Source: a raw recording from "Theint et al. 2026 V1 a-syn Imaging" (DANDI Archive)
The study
Lewy body dementias involve alpha-synuclein aggregates in cortical neurons and impaired visual perception. The authors injected primary visual cortex (V1) of Thy1-jRGECO1a mice with alpha-synuclein pre-formed fibrils, which seed aggregates, or a control solution, then imaged the awake mice through a cranial window over the following months.

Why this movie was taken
It is one of many recordings collected to measure spontaneous and visually evoked activity over time. Mouse 323, awake and head-fixed in front of a black screen, 2 months after injection; the file does not say which injection it got. Upper layers of V1. jRGECO1a is a red calcium indicator that brightens in neurons and their processes when they fire; it does not report aggregates. Left: fluorescence. Right: same field, rise above each pixel's 30th percentile in this clip (dF/F, black 0% to white +97%), smoothed, dim pixels damped; faint flickering grain is photon noise. Excerpt of 59.6 s from a longer recording, 150 frames, 0.4 s apart, each averaging 4 raw frames, so brief events are blurred in time. Frames were rigidly aligned; motion in depth remains. Pixel 1.1 µm; each panel about 0.41 mm wide. No stimulus events are listed. Orientation may be rotated or mirrored.

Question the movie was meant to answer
Which neurons are active without a visual stimulus, how often, and how strongly, as a measure for comparing injection groups and time points?

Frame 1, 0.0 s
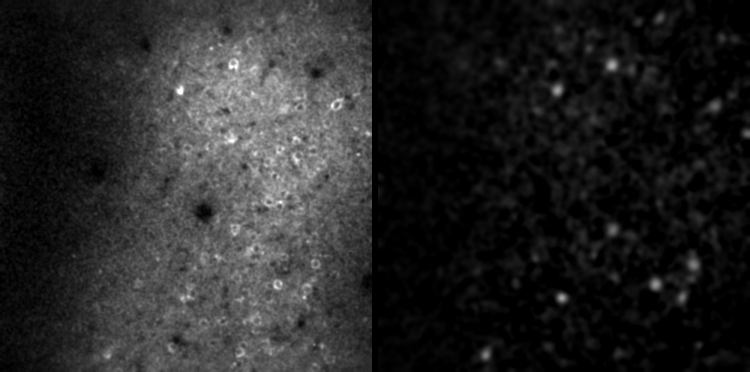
These are the upper layers of V1 in an awake mouse, where the Thy1 promoter drives jRGECO1a mainly in excitatory pyramidal neurons. Many cell bodies appear as small rings because the indicator fills the cytoplasm and is largely kept out of the nucleus, while the haze between them is neuropil, the dense mesh of labelled dendrites and axons. Dark round gaps are probably blood vessels cut across, and the dim flank may lie under a larger vessel or poorer optical access, so silence there cannot be taken as inactive neurons.

When a pyramidal cell spikes, calcium enters through voltage-gated channels and binds the indicator, which brightens within tens of milliseconds. It also fades fast: in V1 of published Thy1-jRGECO1a lines the signal halves in about 0.11-0.18 s (PMC6181368), so a cell that stops firing can lose most of its signal between two of these frames. With only a black screen, firing should come from recurrent cortical input, thalamic drive and arousal or movement. The recording asks how often and how strongly each cell does this; alpha-synuclein seeding might alter it, but this mouse's injection is unknown.

At this moment activity is sparse: about ten soma-sized spots, scattered rather than clustered, stand moderately above their own baseline, several matching bright cell bodies, while the neuropil shows no broad rise. Most visible neurons are near baseline. One frame cannot tell whether the active cells are starting to fire or recovering from earlier spikes.

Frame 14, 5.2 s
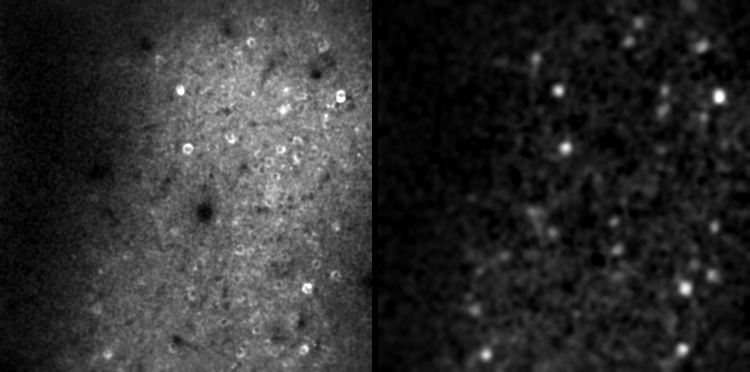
The V1 network passes through one brief shared rise, a silent spell and then a second, broader episode of shared activity. One pyramidal neuron, already raised at the start, climbs to the strongest signal in the field by 0.8 s, holds it through 1.6 s and falls back by 2.4 s, then brightens again from 4.0 s. Because calcium is cleared in a few tenths of a second, the plateau needs continued spiking, and the pattern fits two separate bursts.

Neuropil signal first rises across the field at 2.4-2.8 s, when about a dozen somata light up, including two strong ones among the upper cells that were at baseline just before and are gone by 3.6 s. At 3.6 s no cell stands above baseline and the neuropil is at its floor, so the lull is probably a network-wide drop in synaptic drive.

By 4.8-5.2 s sixteen to nineteen scattered somata are raised together over a clear neuropil rise, several of them strong cells that were quiet at 4.0 s. Such loose co-activation fits shared recurrent input or an arousal change, but behaviour is not shown. Most cells of the 2.8 s episode are not among them, so participation shifts between episodes.

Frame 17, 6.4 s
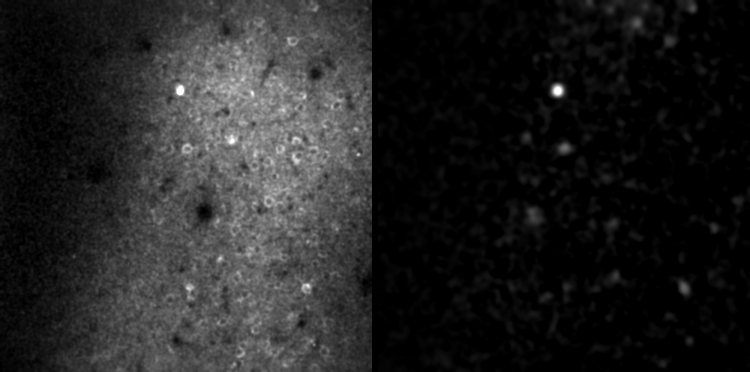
The shared episode peaks at 5.6 s and then collapses within about a second, leaving the network nearly silent except for one pyramidal cell. Neuropil signal reaches about 16% above baseline across the labelled tissue at 5.6 s, halves by 6.0 s and is close to baseline at 6.4 s. Because neuropil pools calcium from many axons and dendrites, this probably reflects a brief wave of shared synaptic drive that then ended.

At the peak the active set is already turning over. The two strongest somata of 5.2 s lose more than half their signal by 5.6 s while several lower cells appear at high level, which is what short bursts staggered within one wave would give with an indicator this fast. One neuron drops to about a third of the display range at 5.6 s, recovers at 6.0 s and is the brightest in the field at 6.4 s; a pause and a second burst explain this, since calcium can clear and refill within 0.4 s. Its high level while its neighbours are quiet means it keeps firing after the shared input has gone. A nearby neuron peaks at 6.0 s and falls by more than half at 6.4 s, which fits a burst ending.

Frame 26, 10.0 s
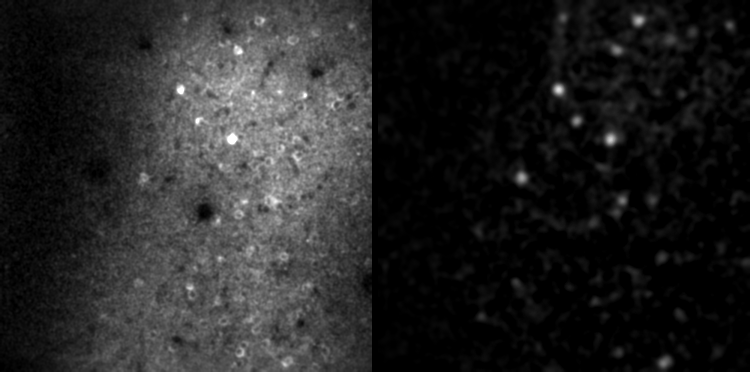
The network goes through a second, weaker wave of shared drive, while individual pyramidal cells burst on their own schedules. Neuropil signal rises across the field by 7.2 s, is highest around 7.6 s at about half the previous peak, lingers through 8.8 s and is near baseline at 9.6 s. About ten somata are raised at its peak, most of them moderately, so the input wave probably contains much subthreshold or distant activity, with local cells spiking only sparsely.

The cell left active at 6.4 s stays high until 7.2 s, declines over the next 1.6 s and rises again by 10.0 s. Clearance alone would finish within one or two frames, so the slow decline probably means that its firing waned gradually. Another neuron is only slightly raised at 8.4 s, is the strongest in the field at 8.8 s and is weak by 9.6 s, a short, intense burst.

By 10.0 s several scattered somata are raised with little neuropil signal. One soma looks bright almost throughout, yet it rises about 78% above its own high baseline at 8.4 s and 61% at 10.0 s, so it is a responsive neuron that fires often, not merely a densely filled cell.

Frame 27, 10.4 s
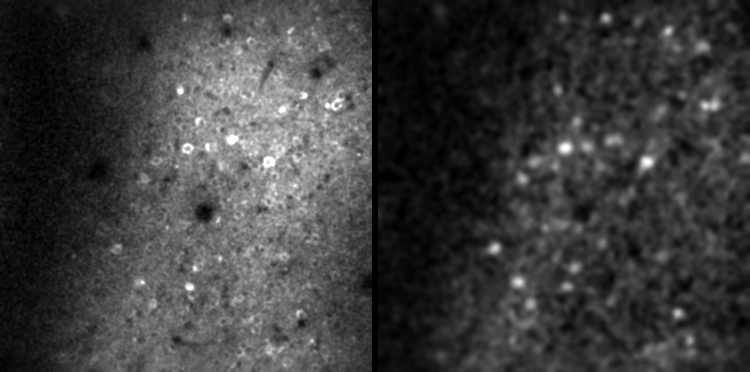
A strong wave of shared drive reaches the whole labelled field within one step, the largest so far, and recruits many pyramidal neurons at once. Neuropil signal jumps from near baseline to about 22%, among upper and lower cells alike, and the number of clearly raised somata goes from about nine to twenty-three. Several of the strongest were at baseline at 10.0 s, which spiking explains: jRGECO1a brightens within tens of milliseconds, and a resting ring hardly differs from the surrounding haze, so a cell that starts to fire seems to appear from nothing. Some cells that were clear at 10.0 s fade in the same step, as expected when their bursts end.

The vessels and the dark unlabelled nuclei keep their places and contrast, so the plane has moved little in this step, although a small depth shift could still sharpen individual rings.

Movement or arousal may have triggered the wave, but neither was recorded. In darkness only about 28% of excitatory V1 neurons responded significantly to locomotion (PMC5030095), so running alone need not recruit the whole network. A stepwise decay over the next frames would favour genuine activity.

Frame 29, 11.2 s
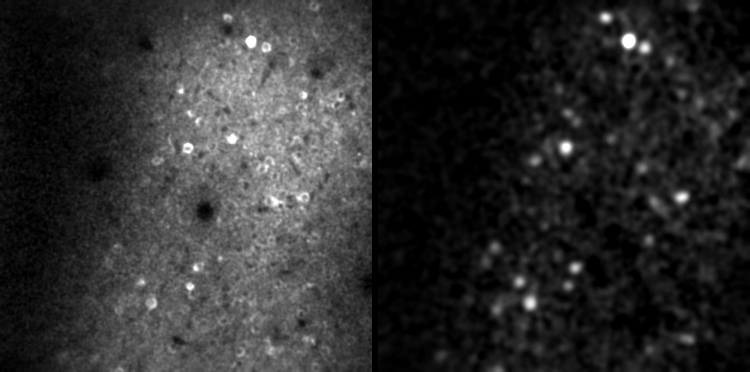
The shared drive subsides while a few pyramidal neurons fire strongly on their own. Neuropil signal falls in steps, remains high at 10.8 s and is still about half its peak at 11.2 s. Indicator clearance alone would be faster, so synaptic input is probably tapering off rather than stopping at once. The pattern of nuclei and vessels now departs modestly from its earlier state, so the brain has probably shifted a little in depth, as it might if the animal moved; the shift is small beside the activity change.

One neuron is only a faint ring at 10.4 s, nearly saturated at 10.8 s and the strongest in the field at 11.2 s. Since its outline was already visible, this climb reflects spikes adding calcium faster than it is cleared. A close neighbour joins only at 11.2 s. Another soma stays near the top of the display throughout, which needs sustained firing. One of the strongest cells at 10.4 s falls from 88% to 48% and then 23%, halving at each step as expected when firing stops or wanes.

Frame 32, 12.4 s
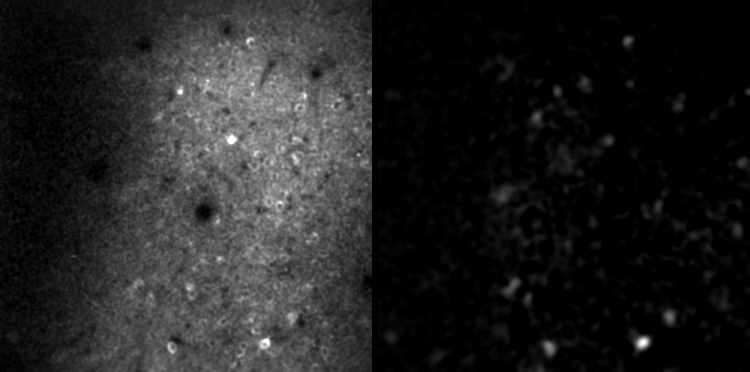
The shared drive runs down into a near-silent network, though a few pyramidal neurons fire on the way. Neuropil signal, about 10% at 11.6 s, falls to 6% at 12.0 s and is almost absent by 12.4 s. By then the nuclei and vessels have returned to their usual pattern, so the small depth shift has reversed as the wave ended.

The strongest neuron at 11.2 s stays at the top of the display at 11.6 s, then dims to 56% and to a faint ring at 27% by 12.4 s, as expected when firing ends and calcium clears. Its neighbour falls from 79% to 24% in one step, and one neuron that is strong at 11.6 and 12.0 s falls from 87% to 16% in the next. Both are compatible with bursts that simply stopped, given how fast this indicator decays.

Near the lower edge, a neuron at baseline at 11.6 s reaches the display maximum at 12.0 s and remains strong at 12.4 s while the rest quieten, a separate burst joined more weakly by another lower cell. One soma remains bright but shows little dF/F, consistent with a high reference level.

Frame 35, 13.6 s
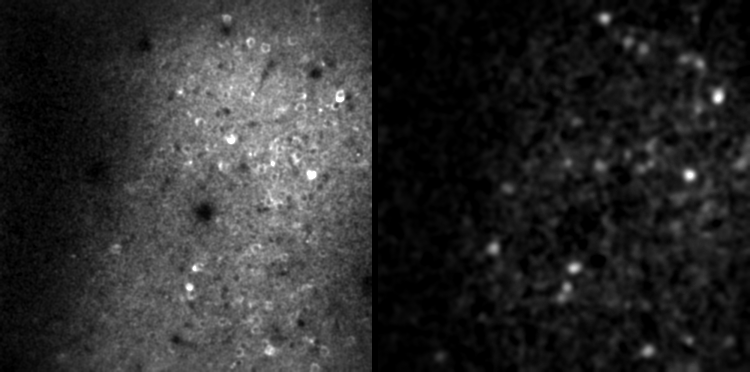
The network drops to one of its quietest points so far and then enters a new episode of shared drive. At 12.8 s neuropil and almost all somata are near baseline. By 13.2 s neuropil is raised across the field with several moderately active cell bodies, and by 13.6 s about a dozen scattered pyramidal neurons stand out above it. That order fits synaptic input arriving broadly before a minority of cells spikes hard, perhaps with arousal. The dark nuclei and vessels keep their pattern through these steps, so the change is mostly activity rather than a new plane.

The clearest firing is in a neuron near the better-lit flank: at 12.8 s its ring has sunk almost into the haze although its dark nucleus is still in place, and it brightens there to 40% at 13.2 s and 87% at 13.6 s. A solid soma elsewhere rises from 8% to 86% in one step at 13.6 s, most simply a fast burst.

The lower-edge neuron still strong at 12.4 s falls to a faint ring within 0.4 s, about what clearance alone gives when spiking stops.

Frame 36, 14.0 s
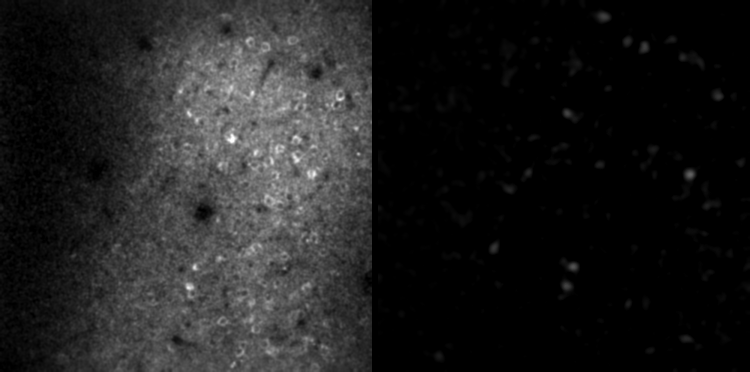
The episode of shared drive ends almost as abruptly as it began. Neuropil signal, raised across the field at 13.6 s, is near baseline at 14.0 s, and nearly every active pyramidal neuron dims with it. Input has probably stopped and calcium is being cleared; a fall this fast is within reach of jRGECO1a, whose signal in comparable mice halves in 0.11-0.18 s (PMC6181368). The vessels and dark nuclei show no change of plane. Several resting somatic rings look crisper without any dF/F rise, because the neuropil haze around them has dimmed.

Many of the neurons active at 13.6 s are still weakly raised in the same places. The strong solid soma keeps about a third of its signal and the cell near the better-lit flank about a sixth, while the pair among the lower cells remains faintly raised. This residue is what decay after real spiking should leave. A strong neuron near the lower edge loses almost all its signal, so it probably stopped firing slightly earlier. The persistently bright soma still shows little dF/F.

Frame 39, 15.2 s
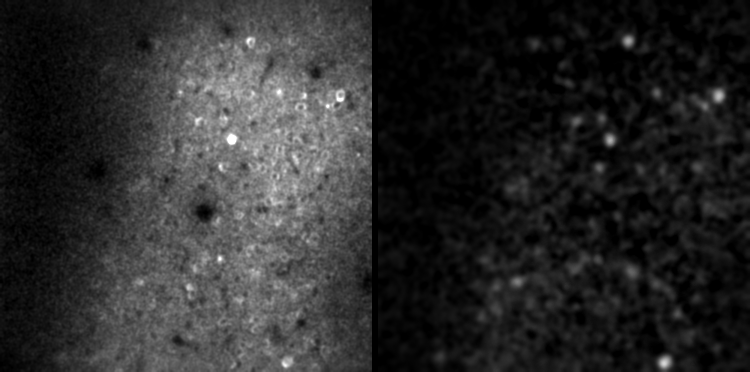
A new episode of shared drive builds over about a second, while a few pyramidal neurons fire in succession. Neuropil signal returns weakly at 14.4-14.8 s and by 15.2 s covers much of the labelled tissue, so input is probably recruiting the local network progressively. Resting rings become harder to see as the haze brightens around them; the vessels and nuclei stay as they were.

The best evidence for firing is the ring-shaped neuron near the better-lit flank, the same cell that led at 13.6 s. Visible throughout, it climbs from 15% at 14.0 s to the strongest signal at 14.8 s and eases to 62% by 15.2 s, so it fires a second burst within about a second of the first. Two lower cells peak at 14.4 s and then fade stepwise, as their firing wanes and calcium clears.

The persistently bright soma again shows a clear dF/F rise, about 50% at 15.2 s, and changes from an irregular to a full round shape as it brightens, which calcium filling the whole cell body would explain. A soma near the lower edge goes from 9% to 69% in one step at 15.2 s, probably a burst beginning.

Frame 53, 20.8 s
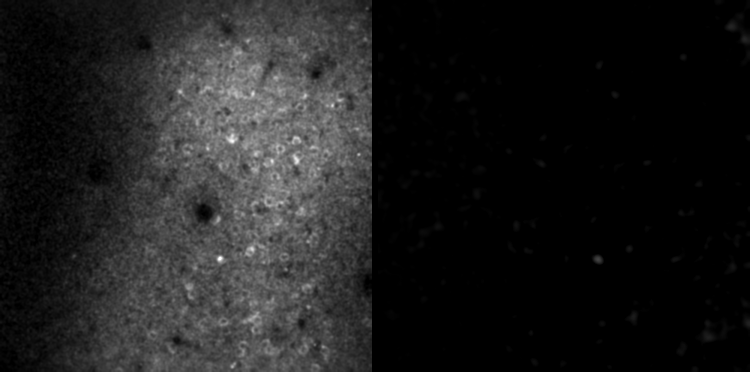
The shared drive carries on for about four seconds, with different pyramidal neurons taking turns, and then the network falls into an almost complete lull. Neuropil stays raised at about 11% from 15.6 to 19.6 s, apart from a brief dip at 17.6 s, then drops to a third of that at 20.0 s and to baseline or below by 20.8 s. Recurrent input has probably been withdrawn, letting calcium clear.

The neuron beside the large round vessel is strong from 15.6 to 16.8 s, falls to 5% at 17.6 s, is the brightest in the field from 18.0 to 18.8 s and then fades over about two seconds. Its place beside the vessel does not change, so these are two sustained bursts of about a second each. A lower neuron rises from 18.0 s, peaks at 18.8 s, is still strong at 19.2 s and fades by 20.0 s, another burst of about a second.

At 20.8 s many somatic rings are crisp yet show almost no dF/F, so these cells are in focus and probably resting. The persistently bright soma is irregular again and clearly dimmer, as if its frequent firing had paused. One small neuron below the round vessel is the only cell that stands out.

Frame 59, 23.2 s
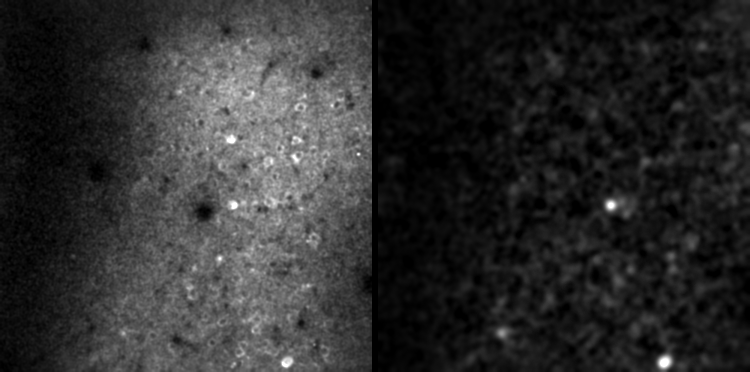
The network comes out of its lull as shared drive returns haltingly and two pyramidal neurons become strongly active. Neuropil stays near baseline through 21.6 s, rises at 22.0 s, dips at 22.4 s and recovers by 23.2 s to nearly the level of the previous episode, so input probably resumes in pulses rather than as one wave.

Two neurons rise together in two steps. A lower-edge neuron goes from baseline at 22.4 s to a weakly raised ring at 22.8 s and a bright, filled soma at the display maximum at 23.2 s; a neuron near the large round vessel goes through 34% to 87% in the same frames. Brightening in place from an outlined ring is what spike bursts should look like, and their shared timing with the returning neuropil suggests common input. Vessels and nuclei keep their pattern, so refocusing is unlikely to explain both.

The small neuron below that vessel stays above baseline during the lull and peaks at 22.4 s, just when neuropil dips, then fades, so it fires independently of the shared drive. The persistently bright soma becomes rounder as it recovers from its dim state in the lull, without rising above its usual level.

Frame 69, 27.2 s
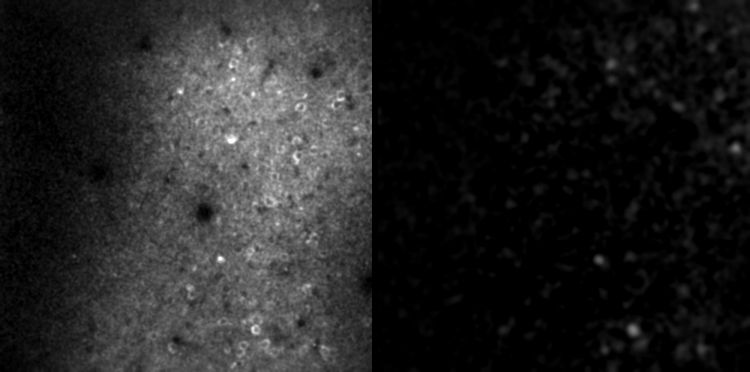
The network makes two more short excursions into shared drive, the second with a brief co-activation of scattered pyramidal neurons, before it quietens. Neuropil signal is low at 24.0 s, strong at 24.8-25.2 s, nearly gone at 25.6 s, back at 26.0-26.8 s and near or below baseline by 27.2 s, so synaptic input arrives in two pulses about a second and a half apart.

The first pulse carries strong single-frame bursts in lower-edge neurons, one at 24.8 s and another at 25.2 s. In the second, two adjacent upper neurons near the slanting vessel become the strongest in the field within 0.4 s at 26.4 s, with over a dozen others raised. Simultaneous bursts from shared input are plausible; one keeps 71% at 26.8 s and remains a weakly raised ring at 27.2 s, so it fired longer, while its partner drops to 37% and then to baseline. A further lower-edge neuron fires in both pulses, at 25.2 and 26.4 s.

Both strong neurons from 23.2 s are down to about 15% by 24.0 s, having halved at each step as expected when bursts end. At 27.2 s many crisp rings show little dF/F, so most of these cells are probably resting.

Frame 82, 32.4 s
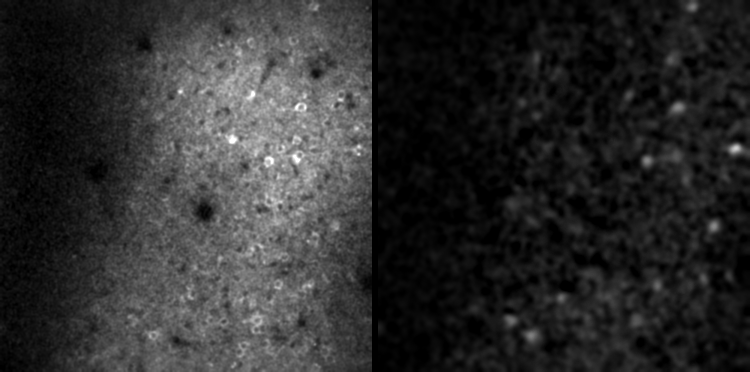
The network passes through three more episodes of shared drive separated by short lulls. Neuropil signal is raised across the labelled tissue from 28.0 to 28.8 s, is near baseline at 29.6 s, returns at 30.0-30.4 s, falls again at 30.8 s and is back from 31.6 to 32.4 s. Synaptic input therefore waxes and wanes about every one to two seconds, while the vessels and nuclei stay in register.

A small soma near the poorly lit flank, the same neuron that was strongest in the first ten seconds, goes from silent at 29.2 s to about 50% at 29.6 s. It therefore starts before the neuropil rises, then holds through the 30.0-30.4 s episode and dims with it. A neuron can thus begin firing without a local neuropil rise.

A far upper neuron is strong from 28.0 to 28.8 s and fades through 39% at 29.2 s to near baseline at 29.6 s, a burst that ended with the wave. The small solid neuron below the round vessel behaves almost oppositely: silent at 28.8 s, bright at 29.6 s, at 71% during the 31.2 s lull and silent again by 32.0 s. It brightens and dims in place beside unchanged neighbours, so this is firing. The persistently bright soma still shows little dF/F.

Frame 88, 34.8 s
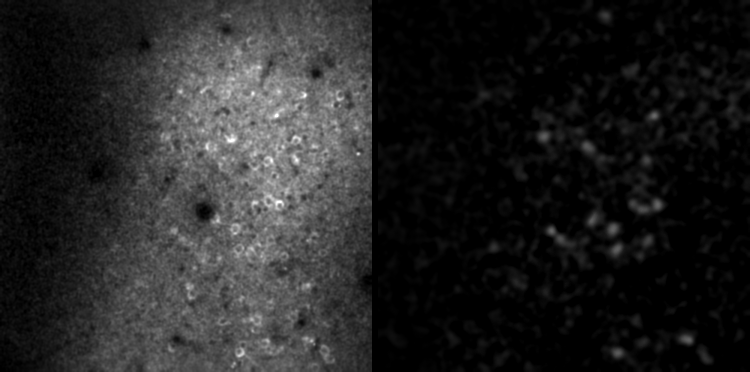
The V1 network's shared drive drops, returns at full strength and then fades, with activity passing between small groups of pyramidal neurons. Neuropil signal persists at 32.8 s, drops by 33.2 s, is back to the same level at 33.6 s, weakens through 34.4 s and is near baseline across most of the tissue by 34.8 s.

An upper neuron that is already a raised ring at 32.4 s becomes a very bright, filled soma at 32.8 s and dims to 66% at 33.2 s and 27% at 33.6 s, a strong burst followed by waning firing and calcium clearance. After it, other cells take over one by one: a mid-field neuron is the strongest in the field at 34.0 s, and at 34.4 s two neurons, one near the poorly lit flank and one beside the large round vessel, jump together to about 80% and fall to about 29% by 34.8 s. A lower-edge neuron is bright at 34.0-34.4 s.

A cluster of weakly raised somata is left near the round vessel at 34.8 s. Their rings become clear together as they brighten, and since vessels and nuclei have not moved appreciably, shared local input is a likely cause, although a small depth change cannot be excluded.

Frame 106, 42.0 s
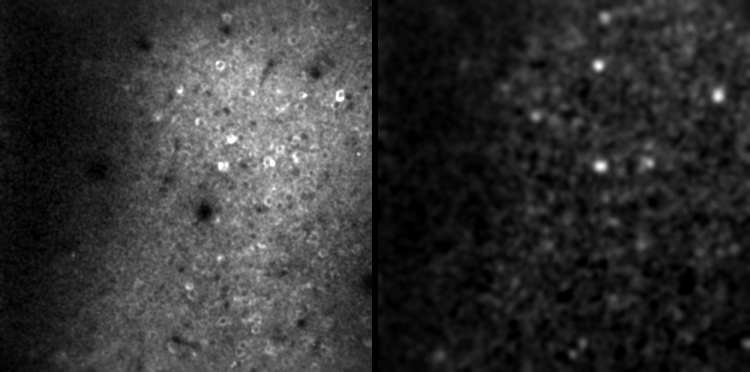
The V1 network alternates between near-silence and sparse bursts, then enters a broad wave of shared drive. At 35.6-36.0 s and 38.4-38.8 s neuropil and nearly all somata fall to or below baseline although many rings stay crisp, so most of these neurons are probably resting. The persistently bright soma also sinks to its dimmest in both lulls, as if its frequent firing had paused. At 38.8 s one small neuron below the round vessel is active alone.

Between these lulls a moderate wave at 36.8 s brings about a dozen cells up. The neuron beside the large round vessel fires from 36.4 to 37.6 s and a lower neuron reaches the display maximum at 37.2 s; both are silent by 38.4 s.

The upper neuron near the poorly lit flank starts at 39.2 s, is the brightest cell at 39.6 s, dims to 44% by 40.8 s, fires again at 41.2 s and is down to 27% by 42.0 s, a decline slow enough to need continued spiking.

By 42.0 s neuropil is raised across the tissue. The ring near the better-lit flank goes from 6% to 81% in place beside unchanged dark nuclei, an upper neuron rises as abruptly, and the soma below the persistently bright one, already at 40% at 41.6 s, reaches 83%.

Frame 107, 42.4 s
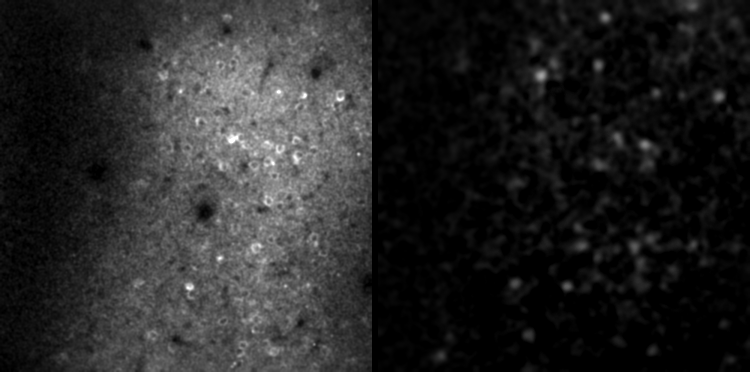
The broad wave of shared drive ends within this single step, and the most active pyramidal neurons dim with it. Neuropil signal falls to about a third of its level, close to baseline over most of the tissue, consistent with withdrawn synaptic input and with an indicator that clears most of its signal in 0.4 s. New crisp rings below the persistently bright soma are cells that become easier to see as the haze dims; the vessels and nuclei do not change with this fall, so depth motion is not needed to explain it.

The three leading neurons fall in parallel, each to between a third and a half of its previous signal: the one near the better-lit flank from 81% to 38%, the upper neuron from 81% to 33%, and the soma below the persistently bright one from 83% to 26%. Such a common decay is what the end of a shared burst should leave.

Two cells go the other way. A soma near the poorly lit flank rises from 14% to 53%, and a lower neuron, already visible as a ring, brightens modestly; both are probably starting to fire as the wave ends.

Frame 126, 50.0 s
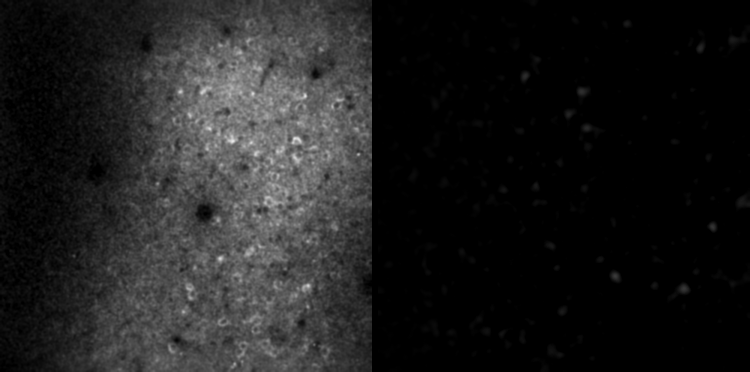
The V1 network fires sparsely, goes through two weak episodes of shared drive, then falls into a deep lull. Through 44.8 s a few pyramidal neurons are strong over little neuropil signal. Two neighbours near the poorly lit flank dominate: one, already at 53% at 42.4 s, keeps firing to a peak of 85% at 44.4 s, and the other climbs from 43.2 s to 87% in the same frame; both are nearly silent by 45.2 s, when the whole field is at baseline. Their common peak suggests shared local input.

Neuropil rises weakly at 46.4 s and more broadly at 47.6-48.0 s, yet only about seven somata stand out, so the input may be largely subthreshold locally. It returns once more at 49.2 s, with about ten modestly raised somata, before the field falls silent at 50.0 s.

A lower-edge neuron not active at 42.4 s brightens by 43.6 s, peaks at 44.0 s, holds to 44.8 s, fires again at 46.8-47.2 s and still shows a crisp, resting ring at 50.0 s. At 50.0 s many rings stay crisp with almost no dF/F, suggesting real quiescence. The persistently bright soma has been much fainter since 45.2 s, most simply because it fires less in this stretch.

